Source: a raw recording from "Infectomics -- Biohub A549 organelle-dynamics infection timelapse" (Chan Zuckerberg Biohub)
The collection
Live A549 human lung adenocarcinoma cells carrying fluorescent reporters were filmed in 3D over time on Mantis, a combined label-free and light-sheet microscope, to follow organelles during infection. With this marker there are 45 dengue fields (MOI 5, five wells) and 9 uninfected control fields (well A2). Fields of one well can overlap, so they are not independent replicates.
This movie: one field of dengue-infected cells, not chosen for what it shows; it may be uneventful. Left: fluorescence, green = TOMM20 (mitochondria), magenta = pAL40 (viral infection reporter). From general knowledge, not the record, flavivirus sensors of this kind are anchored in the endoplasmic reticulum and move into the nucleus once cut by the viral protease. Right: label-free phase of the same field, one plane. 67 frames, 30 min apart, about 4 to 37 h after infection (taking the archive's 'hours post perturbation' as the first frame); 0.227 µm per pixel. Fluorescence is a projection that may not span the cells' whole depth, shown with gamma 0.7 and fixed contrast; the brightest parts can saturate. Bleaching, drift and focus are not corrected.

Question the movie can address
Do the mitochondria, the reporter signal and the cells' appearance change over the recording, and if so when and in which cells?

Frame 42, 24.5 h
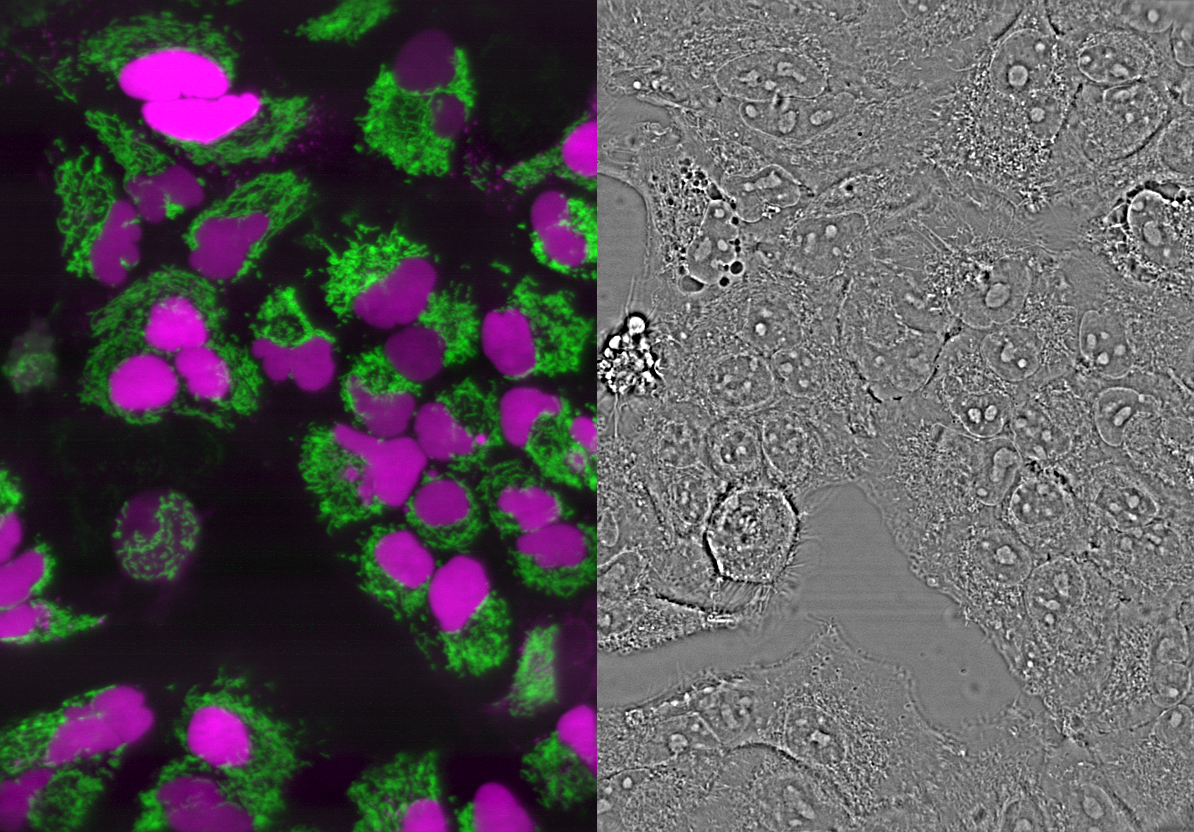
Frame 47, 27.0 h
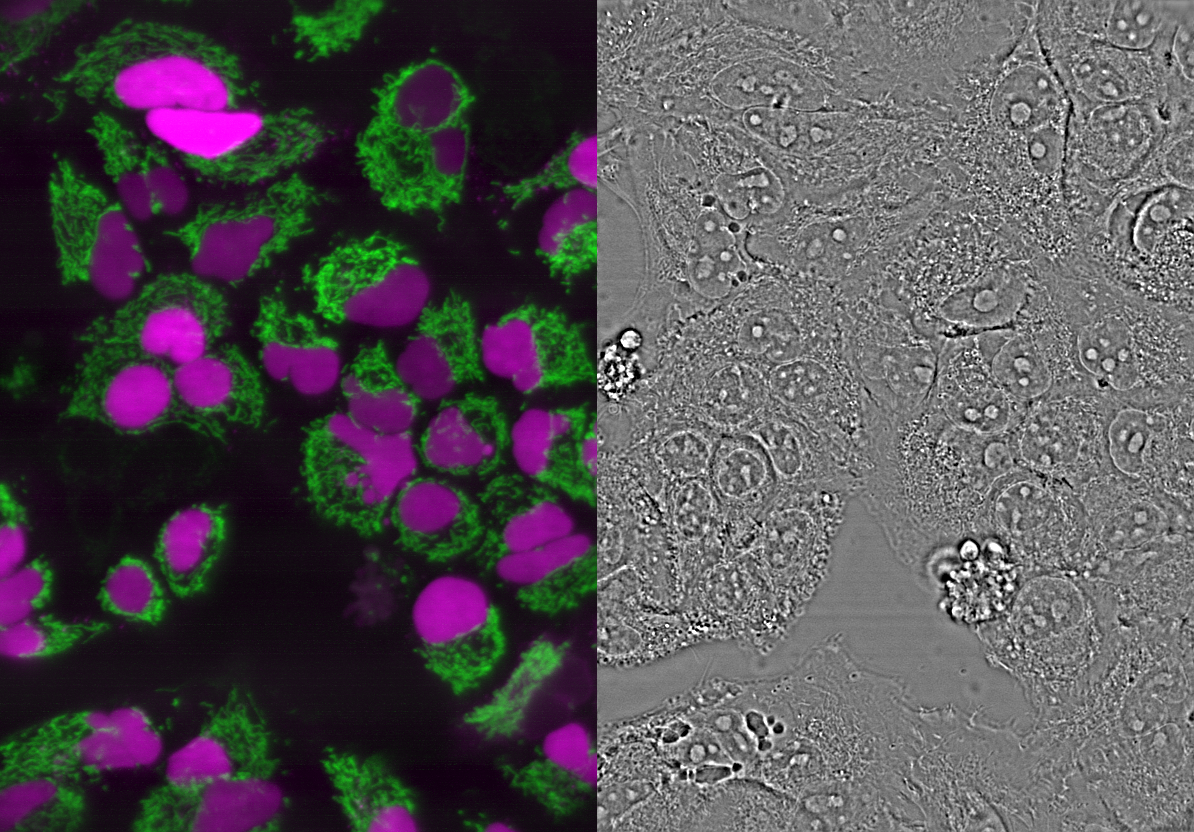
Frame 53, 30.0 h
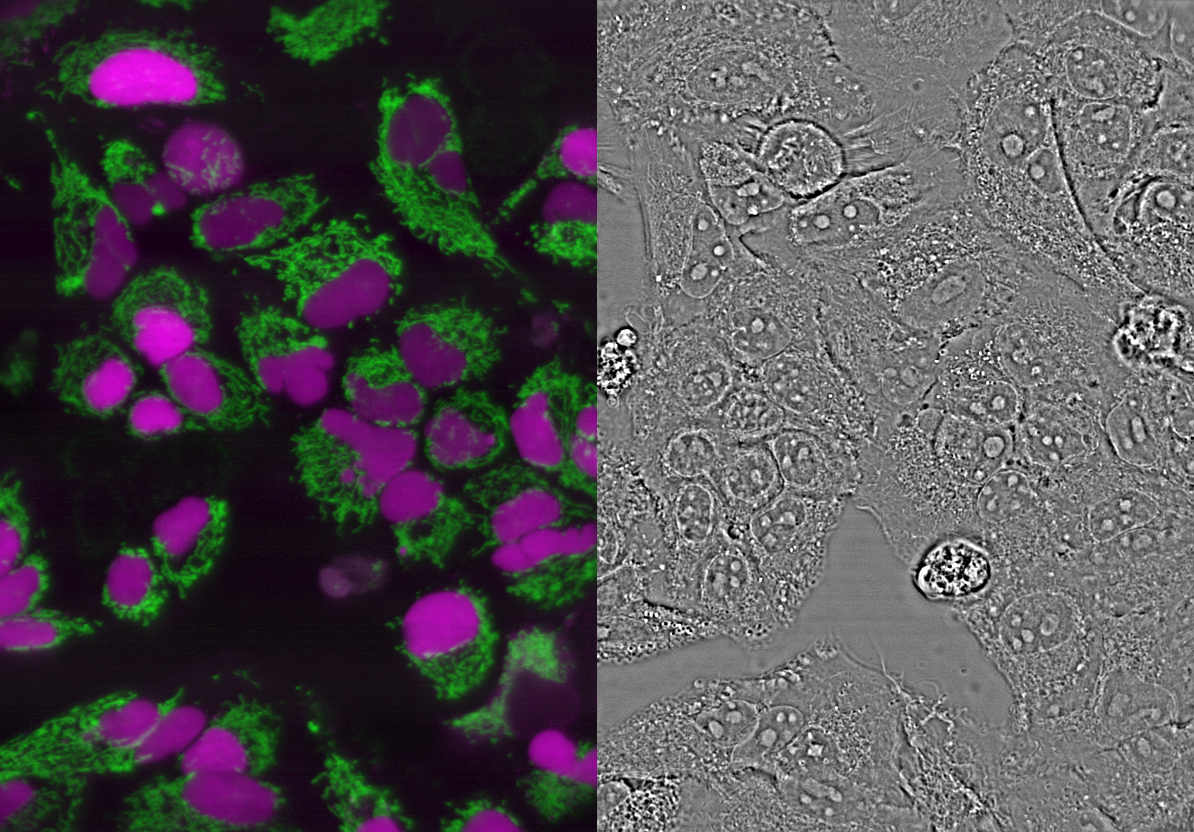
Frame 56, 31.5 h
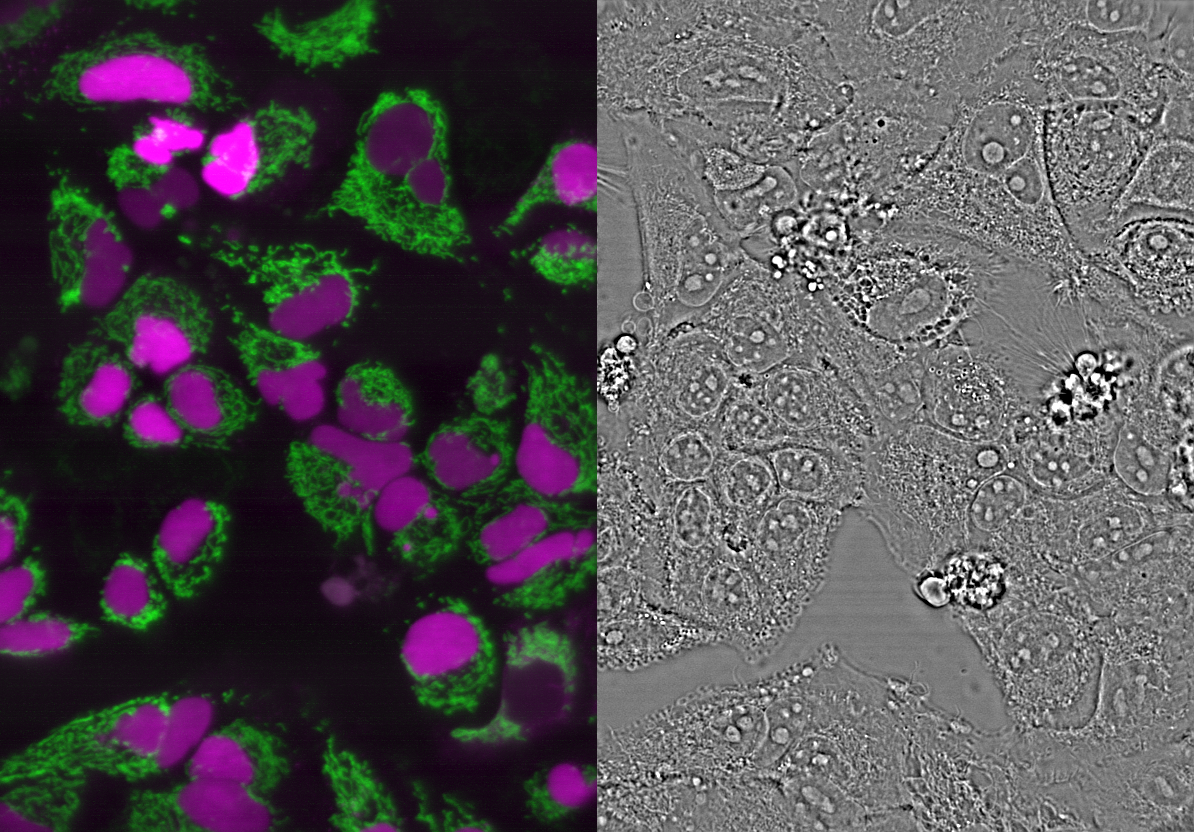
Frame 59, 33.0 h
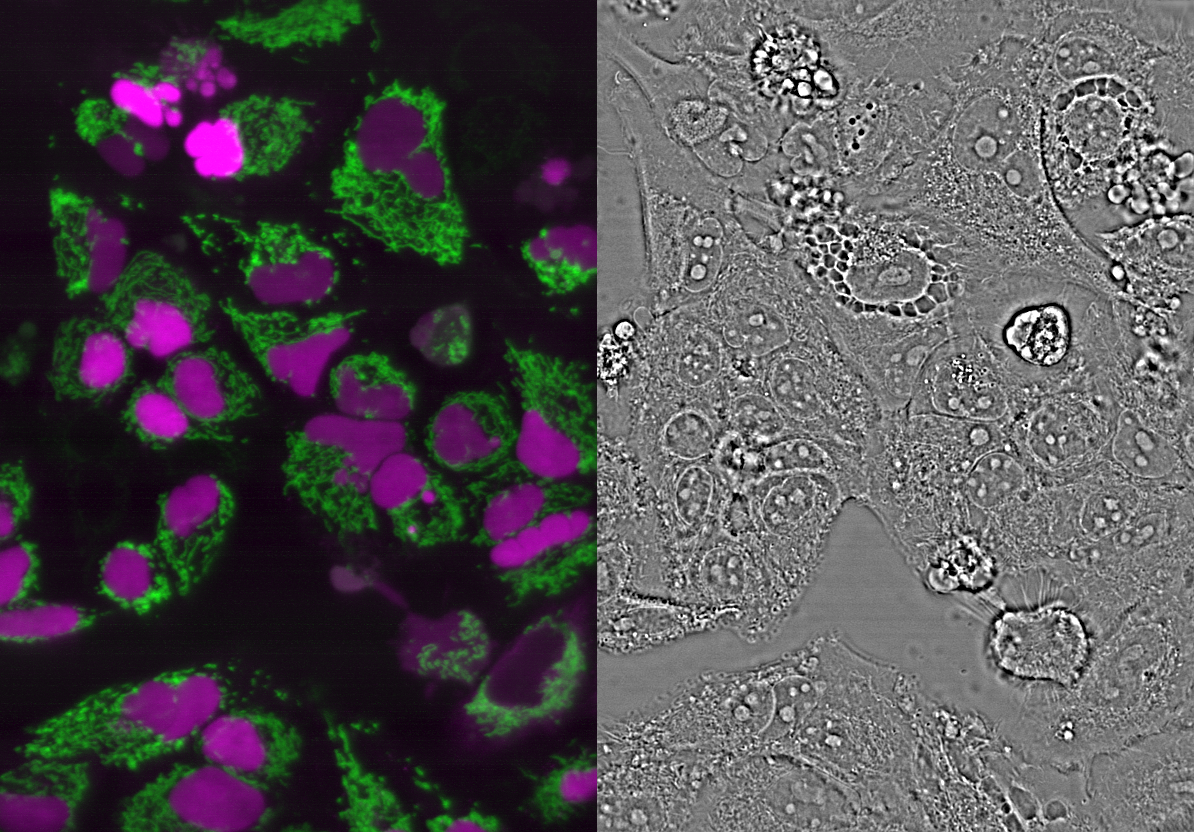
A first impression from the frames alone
Dying cells differ in whether they keep or lose soluble reporter, suggesting more than one way of dying. Some cells lose nuclear reporter in the first frame that shows blebs, while hazy or compacted TOMM20 remains visible in the same place (23.0 h, 31.5 h). Others keep bright reporter in small bodies or a shrunken remnant (33.0 h, 35.5 h), and the latter fades only later. Loss within 30 min while a mitochondrial marker stays visible could mean early membrane rupture, as in lytic death or very fast secondary necrosis, whereas retention fits classical apoptosis (inference). The notes call all of these probable apoptosis.

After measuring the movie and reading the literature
Reporter "loss" at death often partly reverses
When dengue-infected cells bleb and die, the nuclear infection signal seems to vanish in some and stay in others, but in both cells named as losing it part of the signal returned within an hour, so this contrast does not show two ways of dying, although early leakage in a few other cells is not ruled out.

What the films cannot test comes first: with a projection that may not span the cells, 30 min steps and no membrane or caspase marker, neither membrane rupture nor type of death can be measured.

Dengue-infected A549 cells here begin to bleb and die at about 23 h, turning from flat to a refractile ball within one interval. The reader saw some lose nuclear reporter at once and others keep it. In the first bleb frame that is true: the two named loss cells hold 7% and 15% of their former nuclear signal, the two keep cells 27% and 52%.

Within an hour, however, both loss cells (2 of 2) regain signal, to 27% and 45%, while one keep cell falls to 10%. The rebounds survive changes of measuring circle and exceed every rise in 260 blank circles. Irreversible leakage does not predict them, and green bleed-through does not explain them.

Across 18 hand-picked deaths in five wells, 8 regain at least 7 percentage points and 10 do not. Of the five lowest at blebbing, four rise, one of them only briefly. Four of 18 hold 10% or less at one hour. The uninfected movie opened had no comparable deaths. A one-group fit is preferred to two, but simulation shows that 18 cells often could not reveal two groups, so I do not rely on it.

Much loss is expected without leakage: five mitotic cells, presumed intact, keep 39-65% when rounded. Yet deaths lie lower (p=0.007 at first frame, 0.046 at highest frame). Something beyond mitotic-like rounding, such as shed blebs, greater height or partial leakage, must contribute in some cells. TOMM20 did not rebound with the reporter, so movement out of the imaged depth is inferred, not shown. All 18 bodies remain refractile at one hour, which argues against complete collapse but not against pores.

My reading, about 65%, is one apoptotic-looking course: the reporter spreads from the nucleus into blebs, partly out of view, then fades at variable speed. Variable early leakage in a minority stays possible. Two separate programmes are not supported, though not excluded.

The nearest paper opened, PMC8720079, attributes soluble cargo loss before lysis to blebbing, with near-complete loss at lysis. Apoptotic opening of the nuclear envelope is reviewed in PMC7184752, and dengue-induced apoptosis in A549 is reported in PMC3817122. What is left as new is descriptive: this reporter's time course in 18 cells.

Projection and sampling could have produced most of the original contrast: a cell lifting out of the imaged depth for one frame would look like sudden loss. A full-volume sum with an impermeant dye every few minutes would decide it.

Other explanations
1) Two separate death programmes (early lytic vs apoptotic): about 0.1. For: 4 of 18 at or below 0.10 by +1 h; deaths below mitoses. Against: rebound in 2 of 2 named loss cells; one of those four was a 'keep' cell; refractile blebs in all 18. The single-population fit is not strong evidence against (low power).
2) One programme with variable early leakage or quick secondary necrosis: about 0.25, and can coexist with the best account. For: other2 f50, other4 f45 and other3 f57 end at 0.04-0.06. Against: these bodies move or fade from the plane, so detachment fits too.
3) Starting brightness alone: weak (rho 0.46, p=0.053). The named loss cells were dim (508, 522) and keep cells brighter (2686, 813), which exaggerates the visual contrast.
4) Green bleed-through as the rebound: unlikely. A reporter-poor dying cell (other5 f61-67, n=1) has green 99th percentile 50-59 with red unchanged at 27-28; the left-margin cell at f39 has green median 54 with red only 25.
5) Saturation: 0.00 of measured pre-death nuclear pixels at 254 or above.

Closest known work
Nearest: PMC8720079 (passages read). In anti-Fas L929 cells, dextran loss before SYTOX entry is attributed mainly to blebbing, and near-complete loss comes with SYTOX-high lysis. Same: graded, then fuller loss of soluble content. Differs: cell, trigger, cargo, flow cytometry.
PMC7184752 (passages read): review of nuclear-envelope permeability and redistribution of nuclear proteins in apoptosis; same kind of process, not dengue.
PMC9640912 (passages read): ER-anchored NLS reporter for dengue in time-lapse; passages read do not treat reporter fate at death.
PMC3817122 (passages read): dengue MOI 5 in A549 with caspase-3, annexin V/7-AAD and TUNEL; no single-cell reporter.
Not opened: PMC12697764, PMC6288192, PMC10657445, PMC8024479.
Left as new: only the descriptive time course of this reporter in 18 dying dengue-infected cells.

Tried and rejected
The bleb detector gave 16, 15, 10, 13, 21 and 2 onsets (main, other2-5, control); some are vacuoles, mitoses or repeats, so deaths were picked by eye, which is a selection. Dropped: other2 f57 (two nuclei in one body, ratio 0.87), other4 f60 (tiny nucleus, background-dominated 0.99), other2 f49 (ambiguous neighbour), other4 f55-57 (overlapping deaths), mitosis other4 f40 (two nuclei touching). A check returned nothing; its tests were rerun smaller in checks (12 of 18 deaths) and 37. My earlier use of the one-Gaussian fit as evidence for a continuum is withdrawn for lack of power. TOMM20 totals use rough territories contaminated by neighbours. The left-margin cell is clipped by the field edge.

